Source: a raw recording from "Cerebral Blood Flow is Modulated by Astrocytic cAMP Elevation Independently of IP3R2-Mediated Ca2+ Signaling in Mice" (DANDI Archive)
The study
The authors ask whether a rise in astrocyte cAMP changes the diameter of brain blood vessels in mice, and whether this needs calcium release through the IP3 receptor type 2. Elsewhere in the collection, blue light drives cAMP production through bPAC in astrocytes; startle and whisker stimulation serve as comparisons.

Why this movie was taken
It is one of several whisker-stimulation recordings (30 s, 1 min or 2 min) in different mice. This male C57BL/6J mouse, about 20 weeks old, received 2 min of stimulation; the start time is not stored, and whether it was awake is not stated. Somatosensory cortex is seen from above by one-photon macroscope (560 nm excitation). Astrocytes carry Pink Flamindo, which brightens as cAMP rises; vessels are dark and single cells are not resolved. Left: fluorescence at fixed contrast. Right: smoothed change from the first 40 s, black -2% to white +2%, with each pixel's slow trend removed, so slow changes may be lost. It covers 0 to 636 s in 160 frames, about 4 s apart, each averaging 10 of every 20 raw frames (5 Hz). Motion is uncorrected; blood volume, movement and bleaching also alter brightness. No scale.

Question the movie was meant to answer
Does astrocyte cAMP signal change during a recording with whisker stimulation, and if so when, where and in which direction?

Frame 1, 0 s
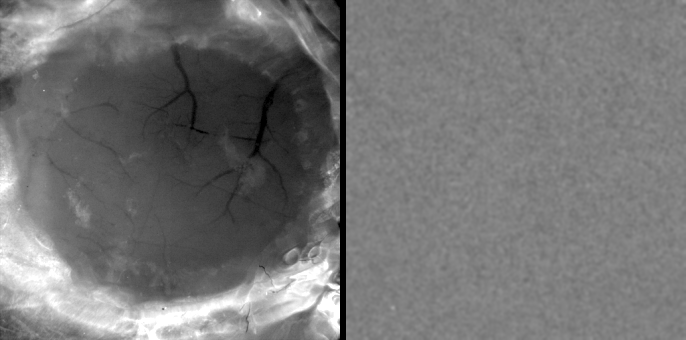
Astrocytes in the mouse somatosensory cortex carry Pink Flamindo, so the light from the window reports their pooled cAMP, with fine processes and endfeet blended together. These cells tile the cortex, contact synapses and wrap vessels. Whisker deflection normally excites barrel cortex through the brainstem and thalamus, and local arterioles dilate within seconds. From other work, astrocyte cAMP rises when noradrenaline, released from locus coeruleus fibres during arousal, acts on Gs-coupled β-adrenergic receptors; adenosine can also raise it. A local sensory drive might therefore give a patch over the whisker area, and arousal a cortex-wide rise. The recording tests whether either occurs.

Pial vessels form two thick branching trunks and finer branches across the window, dark because haemoglobin absorbs the light; arteries and veins cannot be told apart with confidence here. The same absorption means that functional hyperaemia could dim the sensor signal without any fall in cAMP.

At this moment the astrocytes show no regional cAMP departure from their early level: the change map is uniform, fine-grained noise, with no patch or vessel pattern in the close-up. Because this frame belongs to its own 40 s reference, that flatness is partly expected, and it says nothing about the absolute resting cAMP level.

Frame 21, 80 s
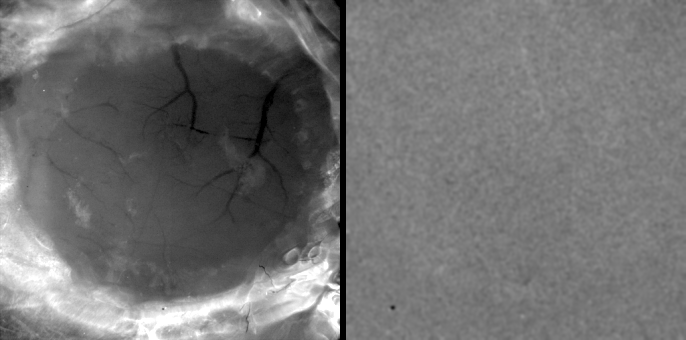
The pial vessels change before the astrocytes show anything that could be called a cAMP response. From 64 s both large trunks lighten by about 0.1% against the cortex beside them, most at 68-80 s. Each leaves a single line centred on the vessel rather than the bright-and-dark pair of a sideways shift, so the blood there is probably absorbing less light. Mild narrowing, less haemoglobin or better-oxygenated venous blood would all do this; in awake mice large draining veins lose haemoglobin early in locomotion, before the whisker region gains it (PMC11931294). Five other whisker recordings in this collection, one from this mouse, show the same vessel brightening starting between 64 and 76 s, so stimulation probably began just after 60 s.

The broad dip at 64-68 s, about 0.35% below the early level, is as deep over bone as over cortex, so most of it is a shared optical change. Added to it, cortex away from the trunks is about 0.15% darker than the upper cortex at 68-72 s, which extra blood could cause. Pooled cAMP shows no sustained change. In other work astrocyte cAMP needed 10 s or more of noradrenergic fibre stimulation and took about 33 s to peak (PMC6981284), so a cAMP rise could still be building.

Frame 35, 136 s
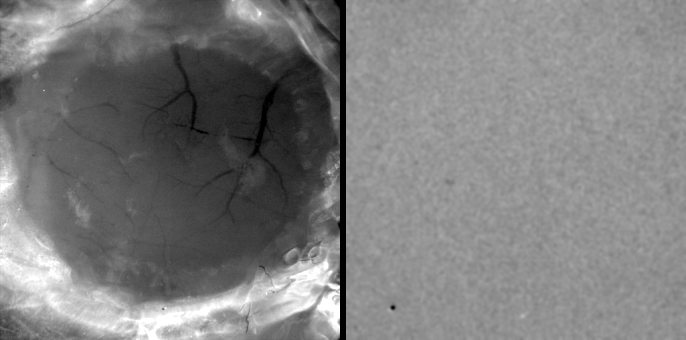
The astrocytes still show no convincing cAMP response, although enough time has probably passed since the whiskers were first moved for a noradrenaline-driven rise to appear. The trunks return to their early brightness by about 96 s, so the vascular change lasted roughly 30 s. At 88 s the pooled signal jumps to about 0.25% above its early level over the cortex and the upper margin while the lower bone stays at baseline. That is tissue-weighted, but it is gone by 92 s, far too brief for cAMP accumulation; a short change in blood volume fits better.

From 100 to 124 s the signal sits slightly above its early level, falls at 128 s, and reaches about 0.35% by 136 s. By then bone brightens almost as much, so illumination, movement or the trend removal is likelier than arousal-driven noradrenaline acting across the cortex.

No patch marks a whisker area, and no dimming follows the vessel tree as sustained hyperaemia might produce. One tiny spot in the cortex away from the large trunks, already darker than its surroundings by 80 s, deepens to about 0.4%; it is far too small for a barrel-field response and may be a local vessel or slight displacement.

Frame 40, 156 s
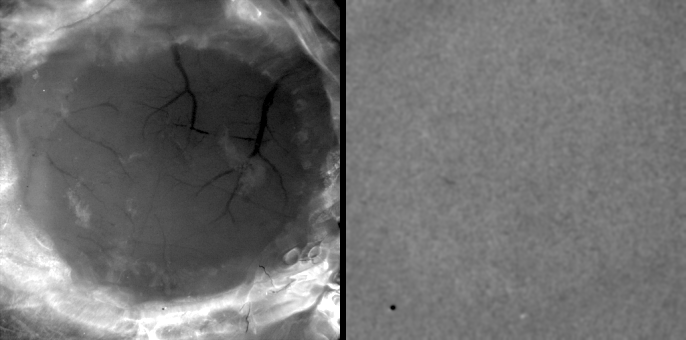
The astrocytes' pooled signal reaches about 0.45% above its early level at 140 s and flickers downward to 0.2% by 152 s. By 156 s it lies just below the early level, a fall of roughly 0.3% from the preceding frame over the cortex and slightly more over bone. Falling astrocyte cAMP should not dim bone, least of all more than the tissue, so illumination or a small movement is the likelier cause. Rising blood volume could add to it, but no vessel-shaped dimming or whisker-area patch appears. As only the last frame shows it, this resembles the earlier brief dips at 68 and 128 s and is not yet a response.

The tiny dark spot in the cortex away from the large trunks now looks like a short streak, which fits a small vessel segment that has filled, or shifted slightly, better than a group of astrocytes losing cAMP.

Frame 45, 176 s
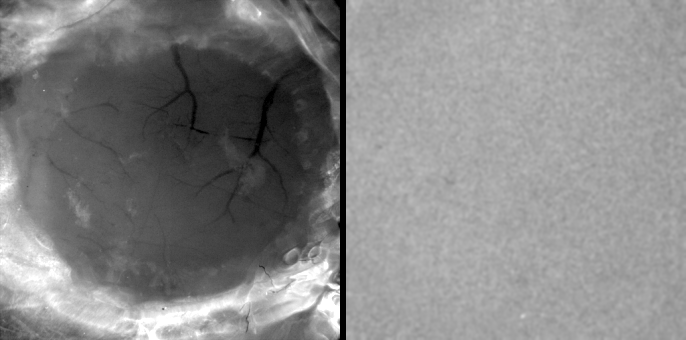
The astrocytes still give no signal that can be read confidently as a cAMP response, although the pooled sensor light swings in both directions. The dip that began at 156 s deepens to its lowest at 160 s, nearly 0.4% below the early level, and then recovers to about that level by 172 s. Cortex recovers 0.1-0.2% ahead of bone from 164 to 172 s, as blood leaving the tissue or a small cAMP rise could produce, but the lead shrinks again at 176 s.

At 176 s the signal steps up to about 0.6% above the early level. Noradrenaline reaching astrocytes throughout the cortex could produce a broad rise, but bone brightens by nearly the same amount (0.56%) and most of the rise comes in one 4 s step, much faster than the half-minute rise of astrocyte cAMP seen with sustained noradrenergic drive (PMC6981284). A small speck on the bone also changes abruptly between 168 and 172 s, so something over the window moved shortly before. A shared optical change is therefore likelier.

No whisker-area patch or vessel-tree pattern develops. The short dark streak stays faintly in place through both swings, consistent with a small local vessel or slight displacement.

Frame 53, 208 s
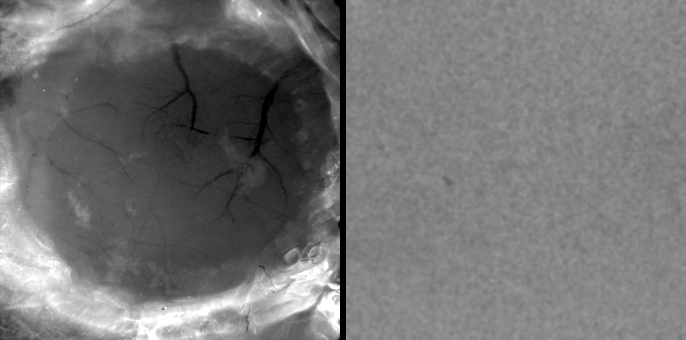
The astrocytes' pooled light stays 0.5-0.7% above its early level for about 20 s, with a small sag at 180 s and a peak at 192 s, then returns to about that level between 196 and 208 s. Its persistence does not make it a cAMP response, because bone follows the cortex to within about 0.05% throughout the rise and the fall. cAMP inside astrocytes cannot light bone so equally, and in other work the astrocyte cAMP rise during sustained noradrenergic stimulation lasted about two minutes (PMC6981284). A shared optical change remains the better explanation.

No whisker-area patch forms. In the two other 2 min recordings examined, the pial trunks darken at about 196 s, as if stimulation had just ended and blood was returning to them; here the trunks darken at most within the noise at 192 s, so neither a local astrocyte response nor a clear vascular after-response is evident. The short dark streak persists and is somewhat more distinct at 208 s. A small vessel segment filling further would do this, as would a slight shift; it is too small to represent barrel-field astrocytes.

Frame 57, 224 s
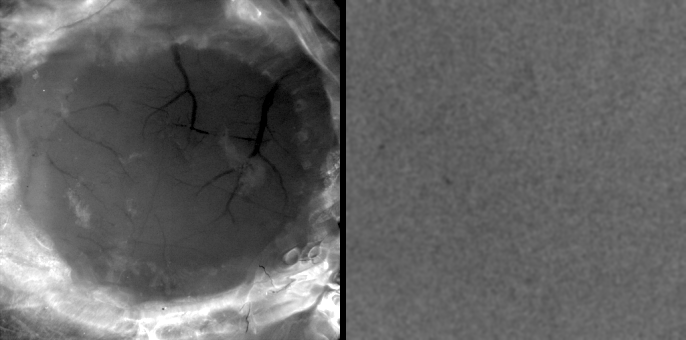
The astrocytes' pooled signal turns downward here. After a small rise at 212 s, it falls over successive frames from 216 s to roughly half a percent below its early level at 224 s. The decline is more gradual than the one-step drop at 156 s and looks slightly deeper over the cortex than toward the lower margin. Blood filling dilated vessels would absorb more light and produce such a fall over seconds. At 224 s a faint dark trace also lies along the upper part of one pial trunk, as widening there would leave, though a slight shift would too and no calibre change is visible directly.

Much of the dimming still reaches bone and rim, so a shared optical component remains likely, and a true fall in cAMP cannot be separated from it. No whisker-area patch forms. The dark streak persists, with another tiny dark spot near the cortical margin, again vessel-sized or smaller. Whether this fall is sustained will decide its weight.

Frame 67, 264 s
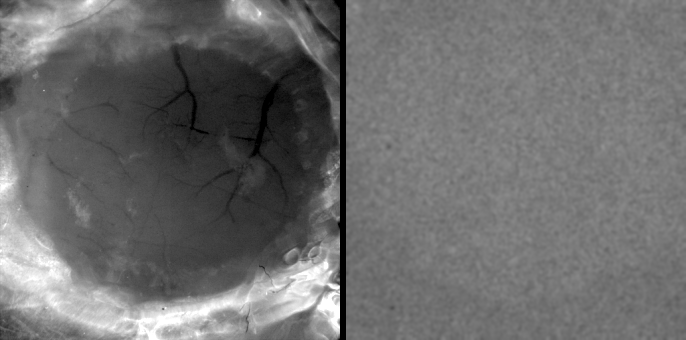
The astrocytes' pooled signal stays low for about half a minute after 224 s before recovering. It holds at 0.3-0.4% below the early level until 244 s, over bone as well as cortex, eases to about 0.2% below at 248-256 s, and is just under the early level at 260-264 s. A fall this long that bone shares equally is a shared optical change, not a loss of astrocyte cAMP.

The recovery is led by the tissue. From 248 s the cortex runs about 0.1% ahead of bone, and at 264 s it is 0.2% ahead, the lower bone remaining darker. This part probably belongs to the tissue. Early cAMP accumulation could produce it, as could blood leaving the tissue and absorbing less light; the excess fills the whole window and also the large trunks, which favours blood. Persistence is the test.

The faint dark trace along the pial trunk is gone. The short dark streak lasts until about 248 s and then disappears, with a slight bright edge at its place by 264 s, so a small shift is at least as likely as a vessel emptying. No discrete whisker-area patch forms.

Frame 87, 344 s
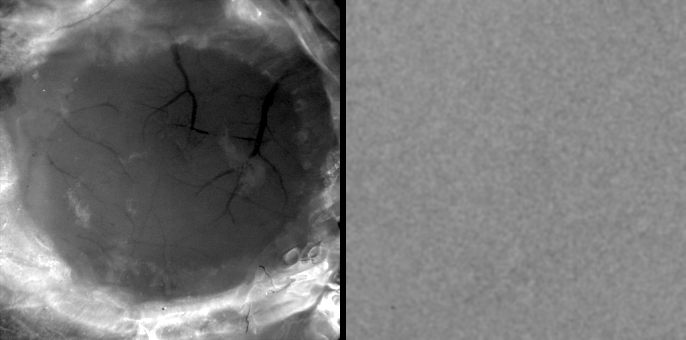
The astrocytes do not sustain the possible tissue-specific rise seen at 264 s. The excess of cortex over bone shrinks to 0.06% at 268 s, returns to 0.17% at 276 s, when the cortex stands 0.3% above its early level and bone only 0.13%, and is gone by 280 s. It therefore came and went over about 30 s and was never more than 0.2%. A cortex-wide cAMP rise could be that weak, but its rapid flicker from frame to frame suits changing blood volume or unstable illumination better.

The pooled signal then moves up and down between about 0.2% above and 0.2% below the early level, with low points at 296, 304 and 328 s and high points at 300, 312 and 336-344 s. Bone follows most of these swings, so they are no evidence for cAMP.

The site of the earlier dark streak now turns bright, from about 276 to 320 s, and is faintly dark again by 328 s. A small structure shifting slightly would reverse the sign in this way; a vessel losing and regaining blood is less likely, and the site is far smaller than a whisker area. No regional patch or vessel-tree pattern forms, so no astrocyte cAMP response can be identified in this interval.

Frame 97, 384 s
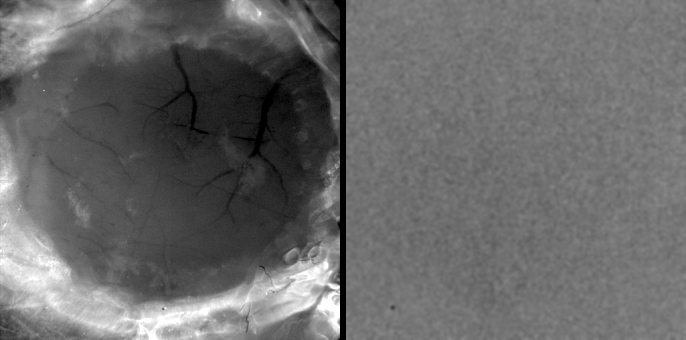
The astrocytes again show no sustained change in pooled cAMP. The signal falls from slightly above its early level at 344 s to about 0.1% below it at 356-360 s, is slightly above again at 364-372 s, then declines through 376 s to about 0.2% below at 384 s. These swings are no larger than earlier ones and extend over bone and rim, so a shared optical change remains the main explanation.

At 384 s the dimming is about 0.1% deeper over central and lower cortex than over the upper cortex and upper margin, and it stops at the edge of the lower bone. Rising blood volume could add absorption there, and a small fall in cAMP cannot be excluded, but the gradient is weak and has no vessel-tree outline. Only if it persists would it suggest a tissue response.

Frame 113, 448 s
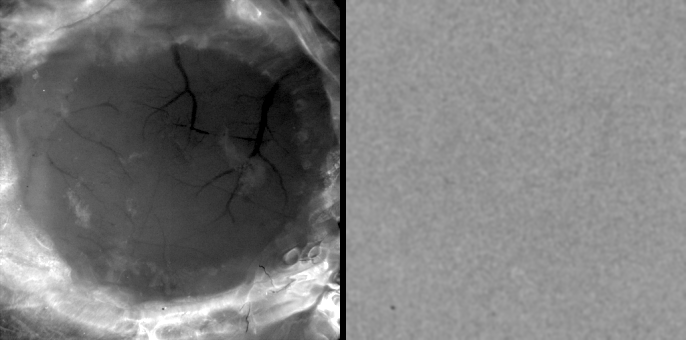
The astrocytes still show no cAMP change that separates from the optical background. The fall over central cortex at 384 s has largely recovered by 396 s, so it fails its persistence test as a tissue response. The signal then sags at 404 and 412 s, and at 416 s the cortex rises about 0.13% while the lower bone does not. A weak bias of up to about 0.1%, strongest over the upper cortex, flickers on until 444 s, with the pooled signal at or slightly below its early level. Blood leaving the upper cortex could give this; as a cAMP rise it is too small and too unsteady to accept.

Between 440 and 448 s the signal climbs to about 0.3% above its early level, roughly half the height of the bright phase near 176-196 s. Arousal-driven noradrenaline could raise astrocyte cAMP cortex-wide, but here bone brightens slightly more than the cortex (0.4%), so shared illumination or movement is the likelier cause. No whisker-area patch or clear vessel tree appears.

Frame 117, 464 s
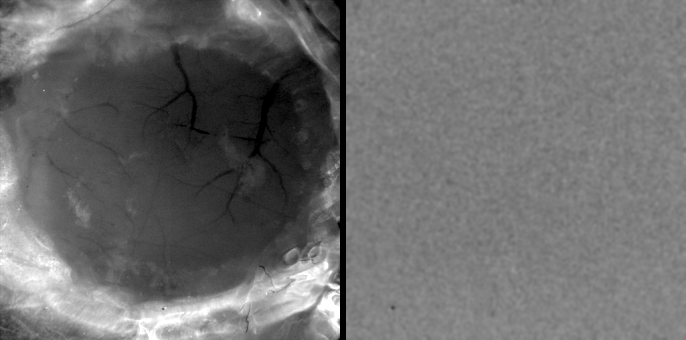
The astrocytes do not hold the raised signal seen at 448 s, so it fails the persistence test as a cAMP response. The pooled light falls by a few tenths of a percent over 16 s, fastest in the first step and then more slowly, and by 464 s it is back at about its early level. Phosphodiesterases breaking down cAMP could give a decline of this shape, and returning blood volume could also dim the cortex. Bone and rim dim almost as much as the tissue between them, however, so a shared optical change remains the simpler explanation.

One pial trunk may leave a faint bright trace at 452 s, as slight narrowing or a small shift would, but it does not last. The short dark streak in the cortex is weakly visible again at 464 s, consistent with a small vessel or displacement. No whisker-area patch forms, so neither a local astrocyte response nor sustained hyperaemia is evident.

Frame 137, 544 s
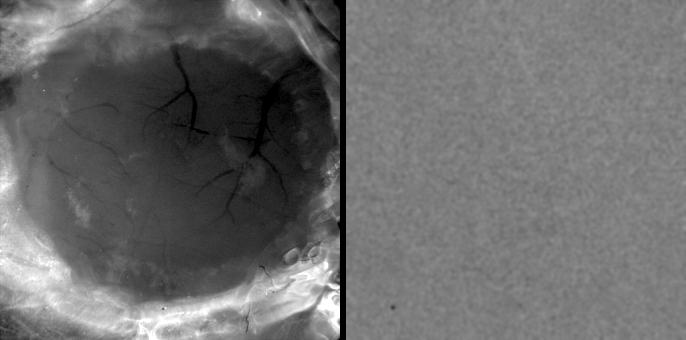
The astrocytes still show no sustained change in pooled cAMP. The sensor light is about 0.2% above its early level at 468-476 s and about 0.2% below it at 496-500 s. From 508 to 544 s it hovers at the early level, with single-frame rises to 0.1-0.2% at 508, 524 and 532 s. Between 508 and 532 s the cortex, most clearly its upper part and the pial trunk there, stays about 0.1% brighter than the lower bone, and by 536 s this excess is gone. A small cAMP increase or blood leaving the tissue could give such a bias. The trunk's share in it points to blood, but it is weak enough for uneven illumination or tilt to explain as well.

At 516 s the lower part of one pial trunk leaves a short bright trace, gone by 532 s. Brief narrowing would let more light through there, but a slight sideways shift would too, and no calibre change is visible directly. Neither a whisker-area patch nor dimming along the vessel tree appears, so these late minutes give no sign of a delayed astrocyte response or sustained hyperaemia.

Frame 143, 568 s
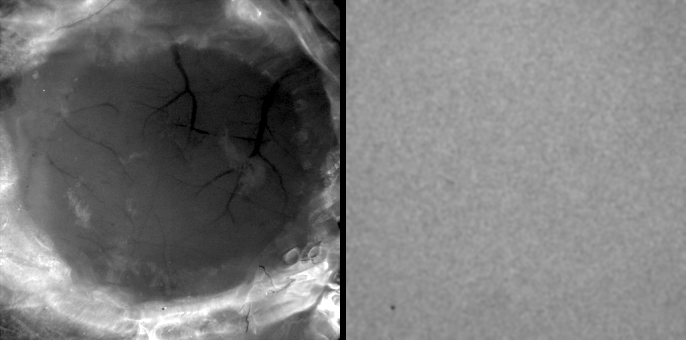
The astrocytes' pooled cAMP signal steps up twice without yet showing a response. It stays near its early level until 552 s, rises by a few tenths of a percent at 556 s, loses most of that by 560 s, and steps up again at 568 s to roughly 0.4% above that level. The first rise is too brief to count as an event, and the second rests on one frame and is no larger than earlier swings that faded.

At 568 s the upper and central cortex brightens more than the lower bone (about 0.4% against 0.25%), but bone brightens too. Astrocyte cAMP accumulation or reduced blood volume could add to the cortical part, while shared illumination or tilt explains most of the whole.

A faint bright trace along part of one pial trunk at 548-552 s disappears, consistent with brief narrowing or a small shift. The short dark streak remains faintly in place. No whisker-area patch forms.

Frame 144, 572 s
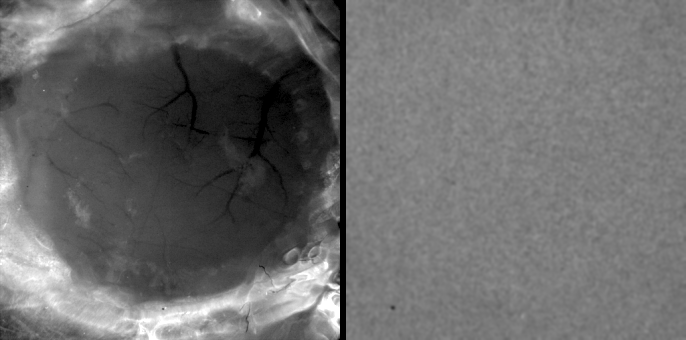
The astrocytes do not hold the raised signal of 568 s, so that step fails as a cAMP response. In one 4 s step the pooled sensor light loses its excess and returns to about its early level. Phosphodiesterases clearing cAMP would be expected to give a slower decline, and they could not dim bone, which falls by almost as much as the tissue. A shared illumination change or small movement remains the simplest explanation.

The cortex nevertheless stays about 0.1% brighter than the lower bone, so the slight cortical bias seen at 568 s outlasts the step. One frame cannot tell a little less blood in the tissue, a trace of cAMP, or uneven light apart. A very faint, short dark mark lies over the upper part of one pial trunk, as slight widening or displacement would leave, but it is close to the noise. The short dark streak persists faintly, and no whisker-area patch forms.

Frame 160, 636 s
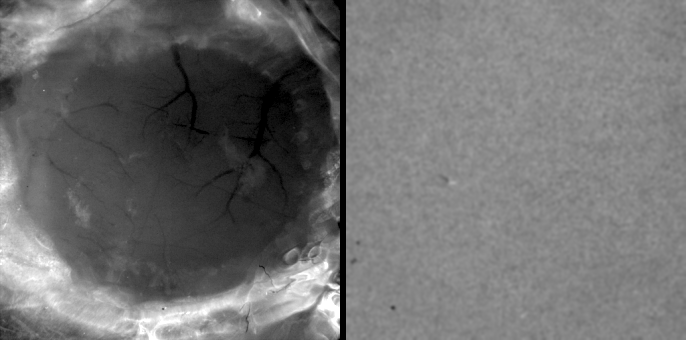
The astrocytes finish the recording without a sustained or localised change in pooled cAMP. After 572 s their sensor light stays within about 0.15% of its early level to 600 s, jumps to about 0.35% for one frame at 604 s and again at 620 s, and ends about 0.15% above it. Both jumps brighten bone by about 0.25% as well and vanish in the next frame, so a shared optical change explains most of them better than noradrenaline-driven cAMP.

The short dark streak in the cortex gains a bright partner beside it, faint by 624 s and clear at 632-636 s. Such a pair is what a small structure leaves when it shifts sideways, which agrees with the earlier reversal of sign at this site and makes local vessel filling unlikely. New dark specks lie over bone at the side margin, where astrocytes cannot be the source.

No whisker-area patch or sustained vessel-tree dimming ever appeared. A small response hidden in the flicker, or a slow one removed with the trend, remains possible. The stimulus time is not stored, and the only change that matches its probable start is the pial brightening near 64-80 s.

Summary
Astrocytes tile the cortex, and their endfeet wrap its vessels. Pink Flamindo reports their pooled cAMP, which noradrenaline can raise through β-adrenergic receptors. Active neurons normally dilate local arterioles, and the added haemoglobin can dim the sensor without any fall in cAMP.

Here the astrocytes showed no sustained or localised cAMP change over 636 s. Their pooled light swung by up to about 0.7%: down at 64-68 and 156-168 s, up from 176 to about 204 s, down from 224 to about 256 s, and by smaller amounts until the end. Bone followed almost all of this, so illumination or movement drove most of it. The change that does look biological is vascular: both pial trunks lightened by about 0.1% against the adjacent cortex from 64 s and returned by about 96 s, while cortex away from them was slightly darker at 68-72 s. Weak excesses of cortex over bone, 0.1-0.2%, came and went at 60, 88, 164-172, 248-276, 416-444, 508-532 and 556-576 s.

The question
The movie answers this only partly. I found no change in astrocyte cAMP that could be separated from the shared optical background, so I cannot give a time, place or direction for a response. The start of stimulation is not stored, but five other whisker recordings in the collection, one from this mouse, show pial vessels lightening from 64-76 s, and the reversal that follows comes later when stimulation is longer. Stimulation therefore probably ran here from just after 60 s to about 180-190 s. Over 60-180 s the cortex exceeded bone by only about 0.06%, no more than at some later times, and no region differed from the rest of the cortex by more than about 0.06% over 60-190 s. The same comparison in a 2 min recording from another mouse finds cortex 0.25% above bone from 72 to 200 s, and another finds a patch 0.1% darker than the surrounding cortex, probably blood. A sustained response of that size is therefore unlikely here. In other work a 10 s air puff gave no detectable astrocyte cAMP rise, whereas prolonged noradrenergic activity did (PMC6981284). A smaller response, one masked by blood, or a slow one removed with the trend remains possible, and if light from brain beneath the bone reaches the rim, comparison with it would hide part of a cortex-wide response.

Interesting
1. The pial trunks lightened at the probable start of stimulation. Draining veins lose haemoglobin early in locomotion (PMC11931294), so a startle-like vascular reaction, without any need for astrocyte cAMP, is one explanation; better-oxygenated venous blood is another. Confidence is moderate that it is vascular and low for the mechanism. Reflectance imaging of haemoglobin with a stored stimulus trigger and whisker or body video would test this.

2. The cortex looks darker late in the unprocessed fluorescence, but so does everything else: by 636 s the cortex has lost about 4-5% and bone nearly 6%. Fading of the fluorescence or of the lamp explains this without falling cAMP. Confidence is moderate. A cAMP-insensitive red reporter would separate them.

3. The short dark streak in the cortex, dark from about 40 s, turns bright from about 276 to 320 s, dark again from 328 s, and has a bright partner by 636 s. A small structure probably shifts sideways; local filling is less likely. Confidence is moderate for displacement and low for its identity. Image registration followed by two-photon imaging at that site would show whether a vessel is there.

